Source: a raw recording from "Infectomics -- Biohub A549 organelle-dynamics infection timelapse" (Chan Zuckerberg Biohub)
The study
Live A549 human lung adenocarcinoma cells carrying fluorescent reporters were filmed on Mantis, a correlative label-free and light-sheet microscope, under three conditions: uninfected (well B2), dengue virus at MOI 5 (B3) and Zika virus at MOI 5 (B4), with 81 fields each. Seeding density is given as 200000 cells.

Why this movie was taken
It is one of the 81 Zika fields in a collection pairing label-free and fluorescence views of infected and uninfected cells. It was not chosen for what it shows and may be uneventful. Left panel: fluorescence, green = CAAX-mScarlet (plasma membrane), magenta = H2B-IFP (nucleus). Right panel: label-free phase of the same field, one plane. No channel reports which cells are infected. There are 11 frames, 120 min apart, from 5 to 25 h after infection (taking the archive's 'hours post perturbation' as the first frame); 0.260 µm per pixel. Fluorescence is a projection that may not span the cells' whole depth, shown with fixed contrast and gamma 0.7; the brightest parts can saturate. No correction for bleaching, drift or focus was added. Fields of one well can overlap, so they are not independent replicates.

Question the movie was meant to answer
What, if anything, changes in the shape, number, position, membrane and nuclei of A549 cells between 5 and 25 h after Zika virus was added?

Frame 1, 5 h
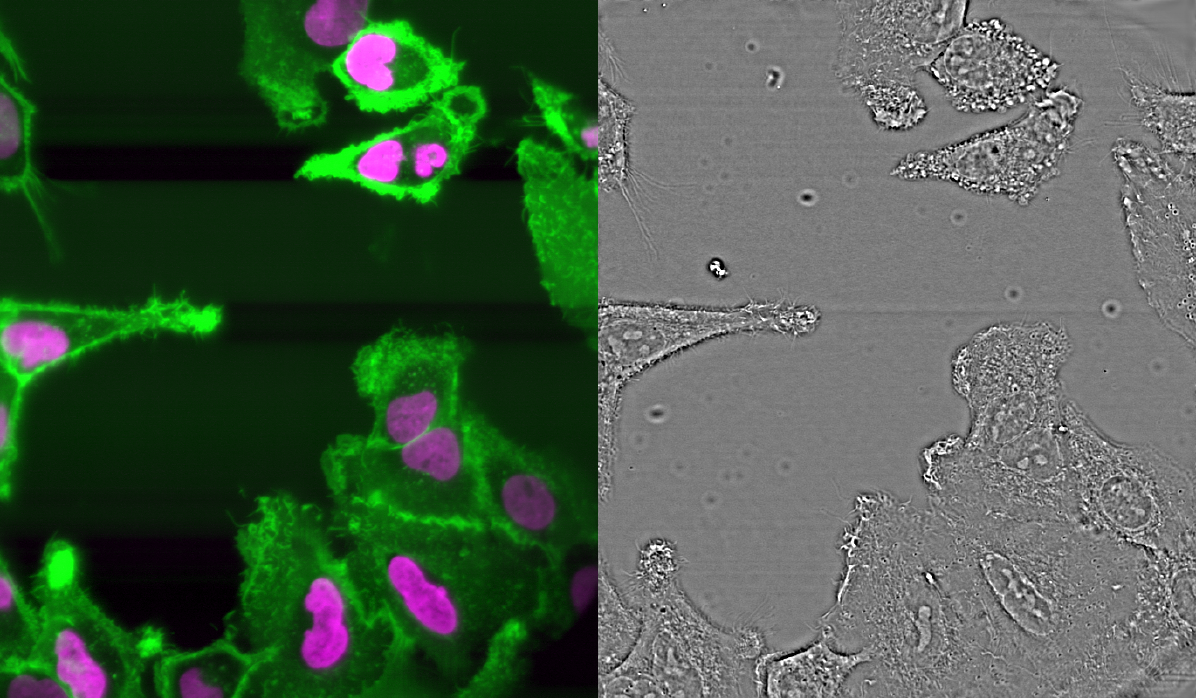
The cells are A549, a motile, aneuploid lung carcinoma line that spreads as loose epithelial sheets. Prenylated CAAX-mScarlet sits in the inner leaflet of the plasma membrane and outlines ruffles, filopodia and cell contacts, while H2B-IFP labels chromatin. From other work, Zika virus enters by endocytosis, fuses in acidified endosomes and replicates on remodelled ER near the nucleus. New virions usually appear around 12–24 h, and overt cell damage often comes later. The movie therefore asks whether infection alters adhesion, membrane, nuclei or survival, though nothing here shows which cells are infected.

At 5 h the population is subconfluent and looks largely healthy. Flat cells in the lower group share membrane-rich contacts and extend ruffled lamellae into open substrate, and their interphase nuclei contain nucleoli visible in phase. On the left, one cell sends out a long process covered in fine protrusions, and another trails thin fibres, probably retraction fibres. Two cells in the upper group are more compact, with knobbly, mScarlet-rich edges; one has an indented nucleus, and the other holds two separate chromatin bodies, the smaller curled into a ring. Those shapes could reflect earlier faulty division or stress; they cannot be assigned to Zika. I see no clear mitotic figure.

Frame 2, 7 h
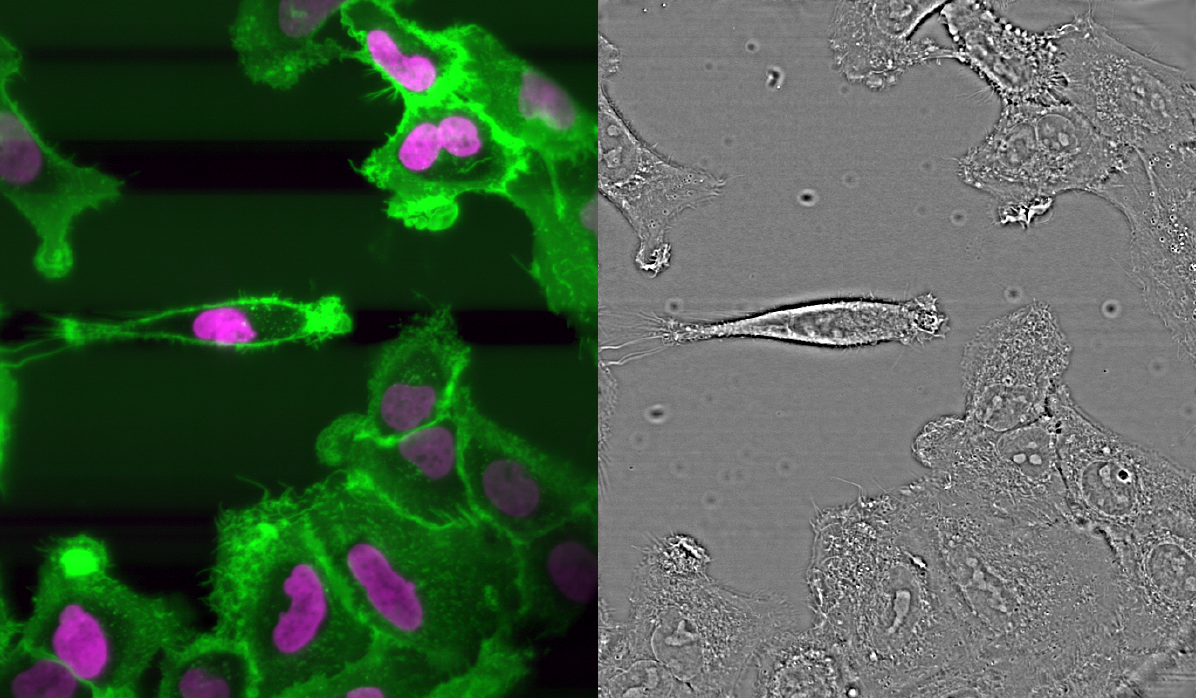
The cells are migrating and spreading with their adhesion and motility intact. The cell that had extended the long process has crawled fully into open space along that axis. Its nucleus moved about three nuclear lengths, farther than its ruffled front, while its rear narrowed to retraction fibres. Probably actin pushed the front forward as actomyosin contraction pulled nucleus and rear after it. The mScarlet dots in its cytoplasm are probably endocytic or secretory vesicles. The upper left cell has also extended a ruffle-tipped process.

The two compact upper cells, if I have matched them correctly after they shifted, have flattened, lost most of their knobbly edges and joined neighbours. The two chromatin bodies in one are now similar-sized, touching nuclei with nucleoli in phase. That revises my first note: the small ring was probably a re-forming nucleus, making this a binucleate cell after incomplete cytokinesis, though the division was not seen.

The lower sheet keeps its contacts. I see no death or clear mitosis, and nothing attributable to Zika.

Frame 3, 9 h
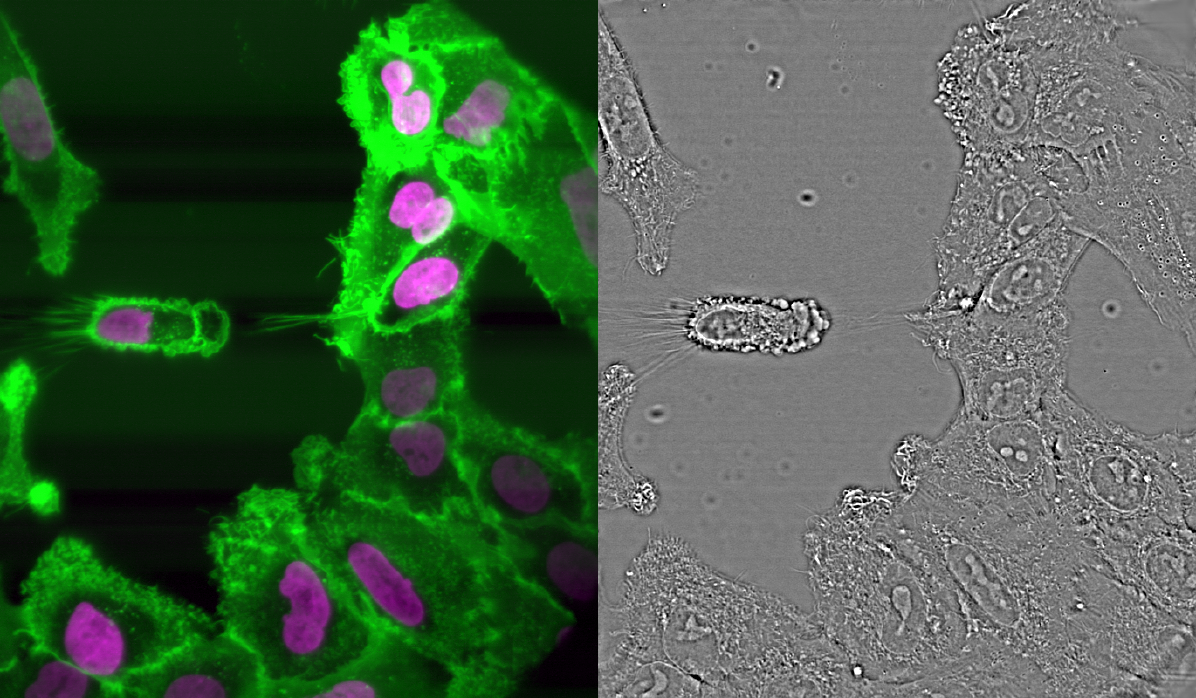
The loose cells are closing the gap by migration, and the upper and lower groups have joined into one continuous column. The lone elongated cell most likely crossed the open space and docked between them. A bright oval nucleus now sits there, roughly three nuclear lengths further on, and retraction fibres trail back along its former path. The compact cell now on that path would then be a second migrant from outside the field, its fibres also pointing back the way it came. The alternative, that the lone cell recoiled, leaves the new nucleus and its fibres unexplained. The compact cell's thick, scalloped edge probably reflects contractile retraction or blebbing; its intact nucleus argues against late apoptosis.

The binucleate cell keeps its two nuclei, and membrane signal crossing one suggests a neighbour overlaps it. The cell above now has a strongly constricted or double nucleus, which the projection cannot resolve. The lower sheet keeps its contacts. I see no death or mitosis, and nothing specific to Zika.

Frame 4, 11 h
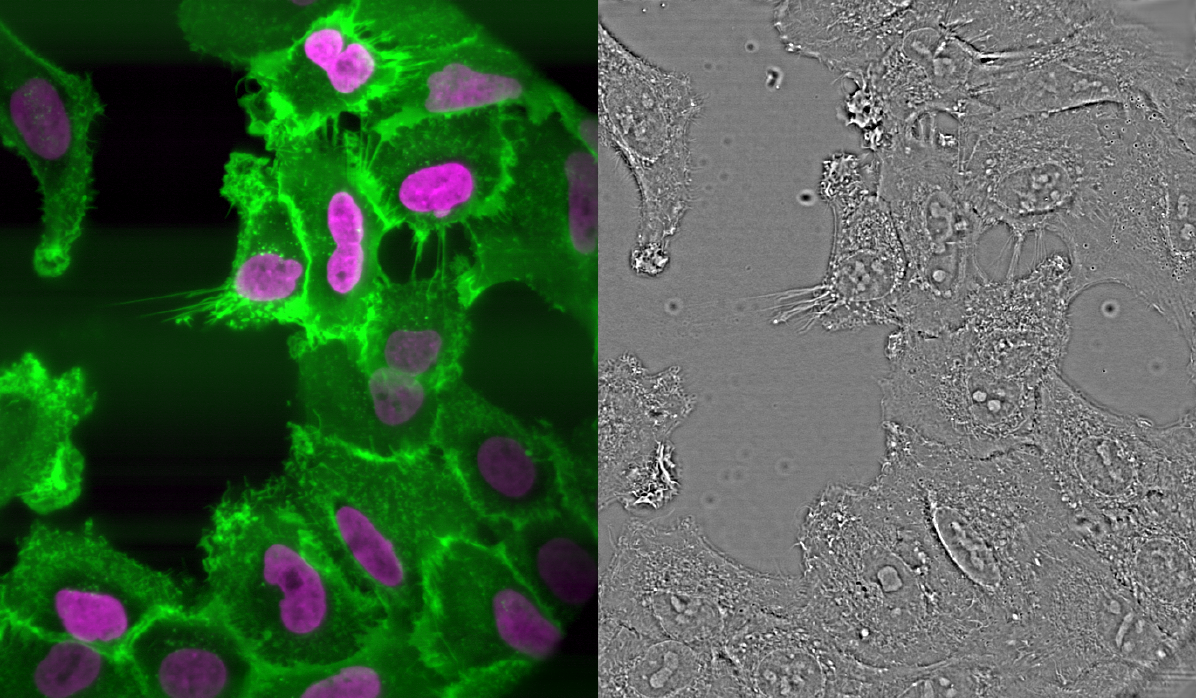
The compact cell recovered and kept migrating, so its scalloped edge at 9 h was a reversible contractile state rather than the start of death. The cell with a matching dim nucleus now lies against the column, about two and a half nuclear lengths further on. It has flattened, extends a ruffle along its new neighbour and trails retraction fibres back along its path, which supports the second-migrant reading. Its mScarlet puncta gather beside the nucleus, probably as recycling or Golgi-associated membrane.

The column is also rearranging. The bright-nucleus cell that I took for the first migrant appears to have slid past the binucleate cell to its other side. A gap has opened behind it, spanned by thin membrane strands that probably mark adhesions not yet released. The binucleate cell's nuclei now line up along its elongated body. The top cell has spread, keeping its double or constricted nucleus, and a broadly ruffled cell is entering from the left.

The lower sheet holds its contacts. I see no death, mitosis or Zika-specific change.

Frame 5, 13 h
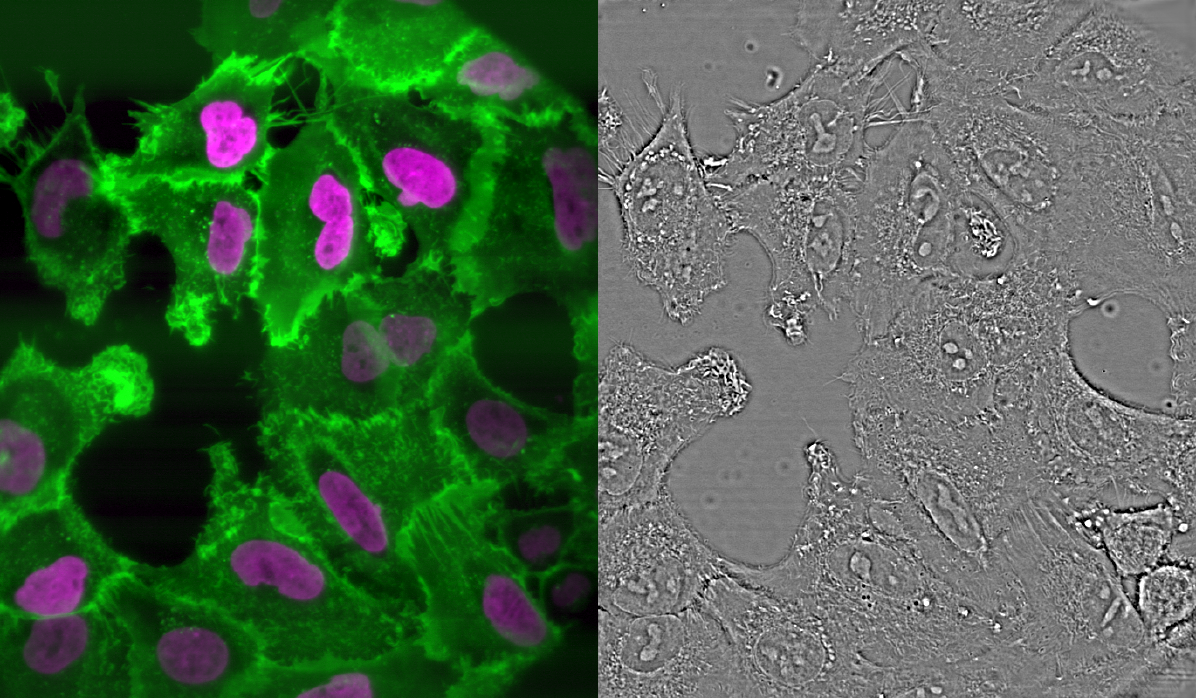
The cells are still closing the open space by migration, and one cell has probably just divided. In the lower sheet near its free edge, two small, compact cells with dim nuclei now sit where one flat cell with a larger nucleus was. Paired daughters that have not yet respread explain this best, though mitosis fell between frames. If so, this is the first sign of cycling here.

The cell with the double or constricted nucleus has moved about two nuclear lengths into the gap, trailing retraction fibres, and its chromatin now looks like one lobed nucleus, which favours lobing over two nuclei. It forms a membrane-rich contact with the former compact migrant and touches the elongated cell from the left. The entering ruffled cell has joined the lower sheet, and a ruffle is filling the hole beside the binucleate cell.

The elongated cell's nucleus is now crescent-shaped around a dim zone. Zika replication sites can indent nuclei in other work, but so can crawling and overlap, and unassigned indented nuclei were present from 5 h. I see no death.

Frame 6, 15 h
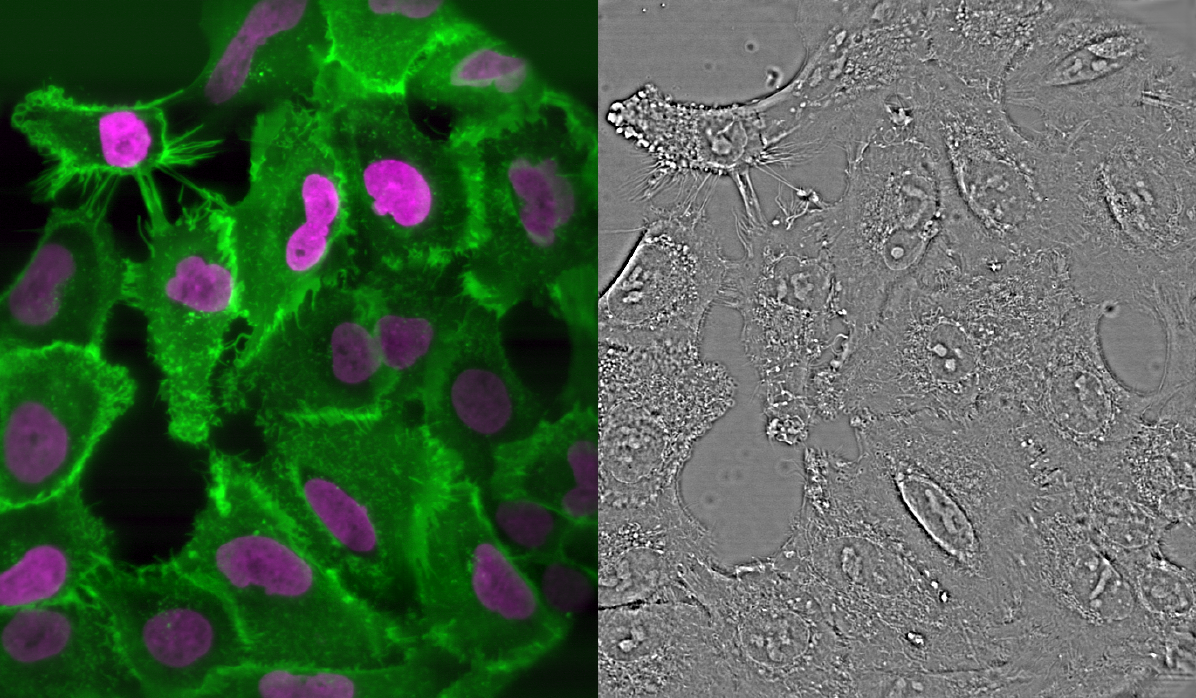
The lobed-nucleus cell has broken away from its neighbours and moved about 27 µm, roughly one and a half nuclear lengths, back toward open space. Retraction fibres fan from its trailing side, and thick membrane tethers still reach the former compact migrant across what was a membrane-rich contact. Probably actomyosin contraction pulled it off faster than its adhesions could release. Its smaller, knobbly body recalls the migrant's reversible state at 9 h, and its nucleus is intact, so I would not call this death or a viral effect.

The migrant has crawled the other way, extending a ruffled process toward the lower sheet while its nucleus became indented. Conversely, the left cell's crescent nucleus has largely straightened, weakening the Zika-indentation reading and favouring mechanical deformation.

The two presumed daughters have flattened into the sheet, supporting division before 13 h. The "binucleate" cell's chromatin now looks continuous through a neck, so a single dumbbell nucleus is possible. The hole beside it has closed.

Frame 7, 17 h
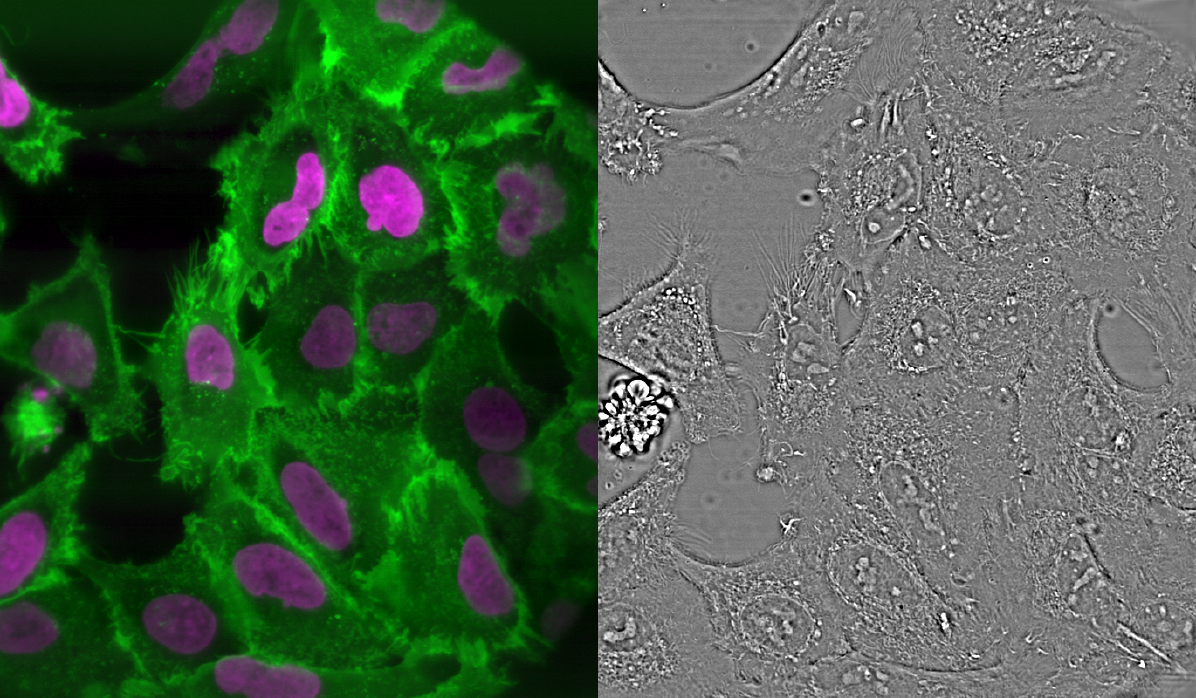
One cell has died, the first death in this field, and apoptosis is the best explanation. Where the broad ruffled cell lay flat in the sheet at 15 h, there is now a small, rounded cluster of phase-bright blebs with condensed membrane signal. Its large oval nucleus has been replaced by small, scattered H2B fragments. Caspase-driven contraction and chromatin fragmentation would fit, although a dead cell drifting in as the ruffled one left remains possible. In other work, Zika-infected A549 layers begin to round up at about 24 h (PMC9431523), so a viral death would be early here. Stress or phototoxicity could also kill a cell, and one death without an infection marker cannot decide.

The surviving neighbours keep moving. The left cell has slid toward the dying one. The lobed-nucleus cell has broken its tethers and is leaving the field. The former migrant has pulled its body further into the lower sheet, leaving a fan of retraction fibres. Its nucleus has smoothed again, supporting mechanical indentation, while several upper nuclei remain bent or lobed.

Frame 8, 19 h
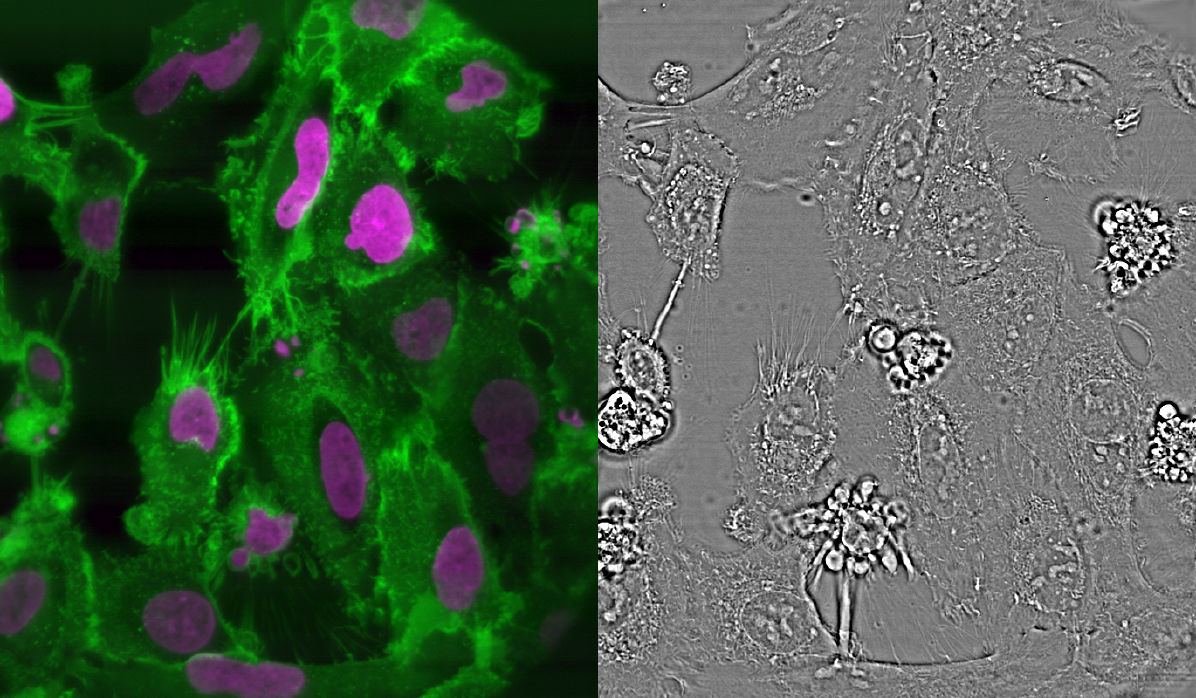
Apoptosis is spreading through the field: at least five more cells appear to have died or be dying, scattered rather than adjoining the first. One of the two neighbouring dim nuclei, the lobed dim nucleus near the right margin and one at the right edge have given way to H2B fragments and phase-bright bleb clusters. At the left edge a bright nucleus has gone and a bleb cluster, cut by the border, lies close by. A fifth cell, in the lower sheet, is probably earlier in the process: it has shrunk around condensed chromatin, opening a hole crossed by fibres and tethers to its neighbours. Caspase-driven contraction would explain this. Three uninfected fields filmed the same way hold no bleb clusters at this hour, which makes illumination alone a weaker explanation and favours Zika, although infection is unmarked.

The survivors still move and adhere. The left cell has been replaced by two smaller cells joined by a strand. Their dim nuclei are each half its nuclear area or less and together hold no more H2B signal than it did, so a division with a lasting cytokinetic bridge is likelier than migration plus a newcomer. The dumbbell nucleus is now a smooth rod, further favouring one nucleus over my earlier binucleate reading.

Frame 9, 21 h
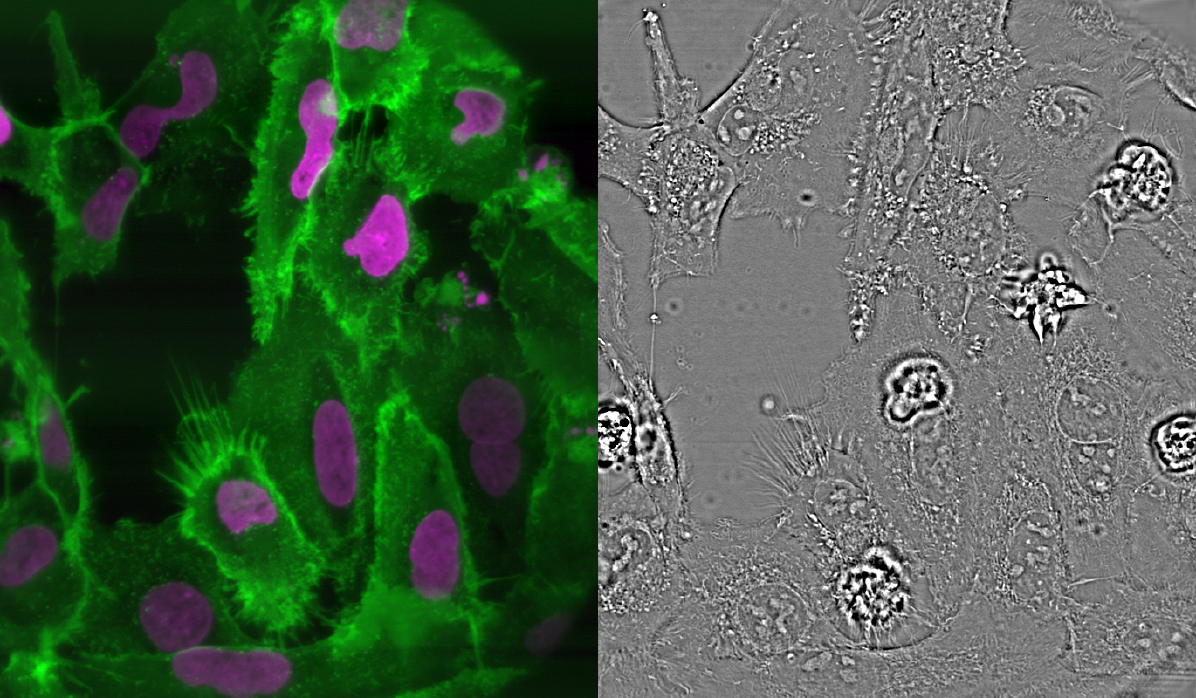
Death continues, but the surviving cells are repairing the sheet around the corpses. A cell between the column and the lower sheet has probably become apoptotic: its dim, smooth nucleus is gone, and a spiky phase-bright cluster with scattered H2B fragments sits beside its former position.

The shrunken lower-sheet cell has completed its collapse. Its remains are now a rounder bleb cluster in phase with no matching chromatin mass, probably because the corpse lifted above the projected depth or its chromatin dispersed. The former migrant has moved nearly two nuclear lengths into the space it vacated, with a ruffled front and trailing retraction fibres, and its membrane outline now takes in the corpse. The hole has mostly closed. This looks like Rac-driven crawling into freed substrate; corpse engulfment is possible but cannot be established.

On the left, the strand between the two probable daughters has thinned to a thread carrying a phase-bright dot, as the lower cell elongated along its neighbour. That fits a late cytokinetic bridge with a midbody, though a stretched tether is not excluded. Motility clearly survives. Uninfected fields still lack such corpses, which favours Zika over illumination, but infection status remains unknown.

